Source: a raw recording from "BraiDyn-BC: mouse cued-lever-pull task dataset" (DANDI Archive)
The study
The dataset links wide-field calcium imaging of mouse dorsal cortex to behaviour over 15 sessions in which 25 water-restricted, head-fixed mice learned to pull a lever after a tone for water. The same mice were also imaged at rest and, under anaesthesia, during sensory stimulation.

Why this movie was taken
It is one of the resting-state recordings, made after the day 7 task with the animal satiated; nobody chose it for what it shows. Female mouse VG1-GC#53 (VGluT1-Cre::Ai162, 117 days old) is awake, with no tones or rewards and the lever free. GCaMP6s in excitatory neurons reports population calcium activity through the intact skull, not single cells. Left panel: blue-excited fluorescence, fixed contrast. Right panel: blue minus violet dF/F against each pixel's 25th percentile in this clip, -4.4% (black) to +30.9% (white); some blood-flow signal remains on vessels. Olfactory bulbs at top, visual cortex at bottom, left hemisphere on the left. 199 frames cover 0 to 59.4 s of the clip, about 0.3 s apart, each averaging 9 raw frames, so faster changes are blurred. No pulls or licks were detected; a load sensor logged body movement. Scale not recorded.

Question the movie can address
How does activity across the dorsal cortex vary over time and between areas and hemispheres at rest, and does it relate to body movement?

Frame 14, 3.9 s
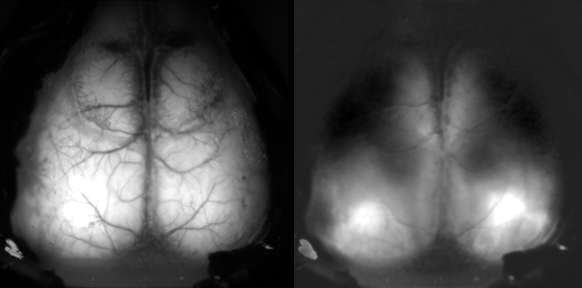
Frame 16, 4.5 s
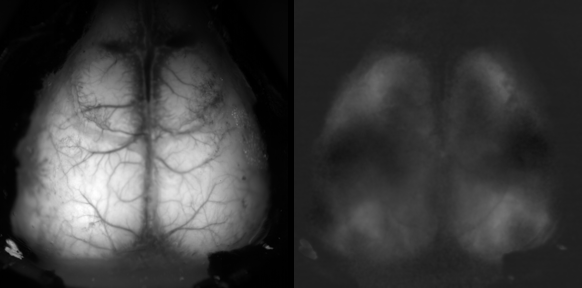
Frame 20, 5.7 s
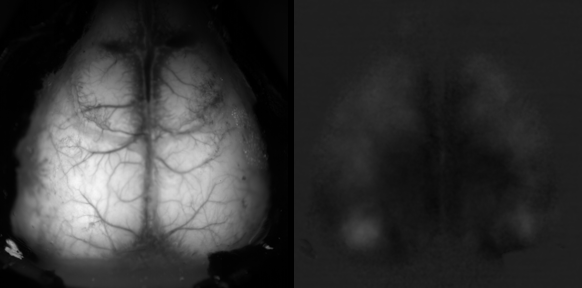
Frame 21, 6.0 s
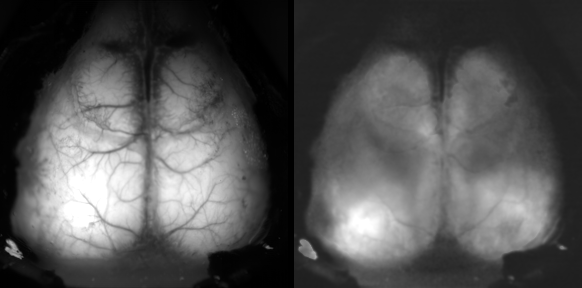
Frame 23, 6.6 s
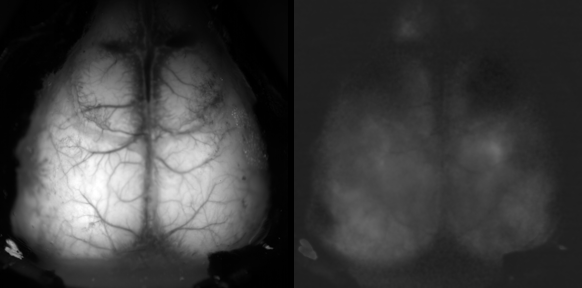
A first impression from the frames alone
Deep visual troughs follow many bursts at a nearly fixed delay of about 1.2–1.5 s. From the frames and notes, bursts at 3.9, 6.0, 8.4, 10.2, 19.8–20.1, 24.0, 48.9 and 53.4 s are followed by depressed visual cortex at 5.4, 7.5, 9.9 (clearest on the left), 11.7, 21.0–21.3, 25.2, 50.1–50.7 and 54.6 s. The notes treat these troughs one at a time and do not report the shared delay. Established knowledge: haemodynamic responses follow neuronal activity by roughly 1–2 s, so incomplete violet correction could produce this. Inference: a neuronal afterdepression or slow network cycle would fit equally well. Exceptions limit a purely vascular reading: right visual cortex is still active 1.5 s after 39.0 and 42.3 s, the 33.9 s trough has no strong burst before it, and at 11.7 s both sides are deep although the 10.2 s burst was stronger on the right.

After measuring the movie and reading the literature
Visual cortex dips are not an after-burst effect
In one minute of a resting mouse, visual cortex often dimmed one to one and a half seconds after a burst, but the delay varied and it was about as dim before bursts as after them, so a special after-effect of bursts is not shown.

Two tests came out against a burst-triggered trough, and one came out against my own first explanation. After bursts with no successor for three seconds, visual cortex was low in 3 of 6 (left) and 4 of 6 (right) cases; before bursts with no predecessor for three seconds it was low in 3 of 7 and 5 of 7. Over all bursts, low levels followed 11 of 22 and 9 of 20, not significantly more than at random times. And a simple model in which burst spacing and slow indicator decay set the delay predicts that delays follow the interval; they hardly do.

What is seen is narrower. The eight listed bursts each have a minimum 1.2-1.5 s later. Blue fluorescence, which does not reach a display floor, shows that four of these are deep on both sides, 6-7% below baseline, and the rest are shallow. Across all bursts the first minimum comes 0.6-1.8 s later. That spread equals that of surrogate traces, although delays of 1.2-1.5 s are commoner than in surrogates, an excess I cannot explain.

The clip also holds a rough two-second rhythm, mainly in its first half, shared by both hemispheres and retrosplenial cortex. It exceeds simple noise, but intervals are no more regular than in surrogates, and none of five other movies shows it. In those movies low levels were as common before clean bursts (32 of 91) as after (34 of 85).

Blood flow is involved but does not settle the matter. Estimated violet falls about a second after bursts. In retrosplenial cortex it falls in four of the eight listed events, but rises in two, including the clearest trough at 11.7 s, where blue drops about 5%. Violet was reconstructed by subtraction, so this needs the measured channel.

My reading, at about 0.45, is irregular slow fluctuation whose low phases flank bursts. A real depression after some bursts, residual blood-flow signal and selection of examples all remain open. Averaging to 0.3 s limits timing, clipping at -4.4% equalises depths, and one minute of ten was chosen; image shifts were at most 0.2 pixel. Slow active/quiet alternation is known from electrical recordings in quiet wakefulness; whether this is the same is untested. The passages of the dataset paper I read do not report it. The decisive test is burst-triggered averaging over all ten minutes, with violet measured directly.

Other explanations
1) Residual blood-flow signal: main cause about 0.15, contributor about 0.6. For: estimated violet (blue minus corrected) falls after bursts, correlation about -0.5 left and -0.68 right at 0.9-1.2 s, so the reader's refuting condition is not met; subtracting violet twice raises the average after-burst level above the before level. In retrosplenial cortex violet falls from pre-burst to trough in 4 of 8 events on both sides (3.9, 19.8, 24.3, 48.9 s). Against: it rises in 2 of 8 on both sides (6.0->7.5, 10.2->11.7 s) while blue drops 2.6-3.8 and about 5%; no positive multiple of simultaneous violet explains those. At 53.4 s violet is nearly flat while blue drops about 3%. For the four agreeing events the coefficient needed is about 1.8-6.5 (arithmetic). A region- or lag-specific contribution is not excluded, and violet is reconstructed, not measured.
2) Real post-burst neuronal depression: about 0.2. For: excess of 1.2-1.5 s delays; delay nearly independent of interval; after the isolated 10.2 s burst both sides dip to about -7.2 and -6.0% and partly rebound; 24.3 s shallower. Against: clean before/after symmetry.
3) Sampling and selection: about 0.2. The 8 examples come from about 20 bursts; the clip is 1 min of 10; 0.3 s averaging limits timing.
4) Display or motion. Clipping makes depths look equal, but blue shows real dips. Estimated image shifts correlate with blue (r=0.70, 0.33) but are at most 0.2 px (sd 0.05), so motion is an unlikely cause though not excluded at edges.

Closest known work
Nearest: PMC5444901 (opened, passages): up/down alternation below 1 Hz in quiet wakefulness and NREM, awake mouse electrophysiology. Same: slow active/quiet alternation at rest. Differs: membrane potential and field potential; no wide-field burst-trough timing. Whether this movie shows the same process is inference.
PMC5401891 (opened, passages): wide-field voltage slow waves; states they also occur in resting wakefulness, including visual cortex. Differs: anaesthesia towards waking, events at 2.35 Hz.
PMC10991327 (opened, passages): standing and travelling waves in awake wide-field calcium imaging. Differs: no post-burst trough in passages read.
PMC5003860 (opened, passages), PMC12119086 (opened, passages): absorption changes confound fluorescence; GFP in V1 drops after visual stimuli. They match the vascular rival, not spontaneous bursts.
PMC7647397 (opened, only a reference hit); PMC5604087 (abstract only).
Left as new: only a description of one clip, with no established effect.

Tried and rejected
Nearly fixed delay: not tighter than surrogates, although 1.2-1.5 s is over-represented. Lower after than before bursts: not found, also with clean isolated bursts. Delay from spacing plus decay: my own first explanation, contradicted by the decay model. Interval regularity: not above surrogates. Depth scaling with burst size: weak. Scaling of simultaneous violet as sole cause: fails in 2 of 8 events. Multi-lag violet regression: large alternating weights, not interpretable. Frontal-visual alternation: correlations -0.25 to 0.17. Body load in 2 s bins: r about -0.1 with blue, too coarse to test the delay. Not possible here: full session, measured violet at full rate, electrophysiology.

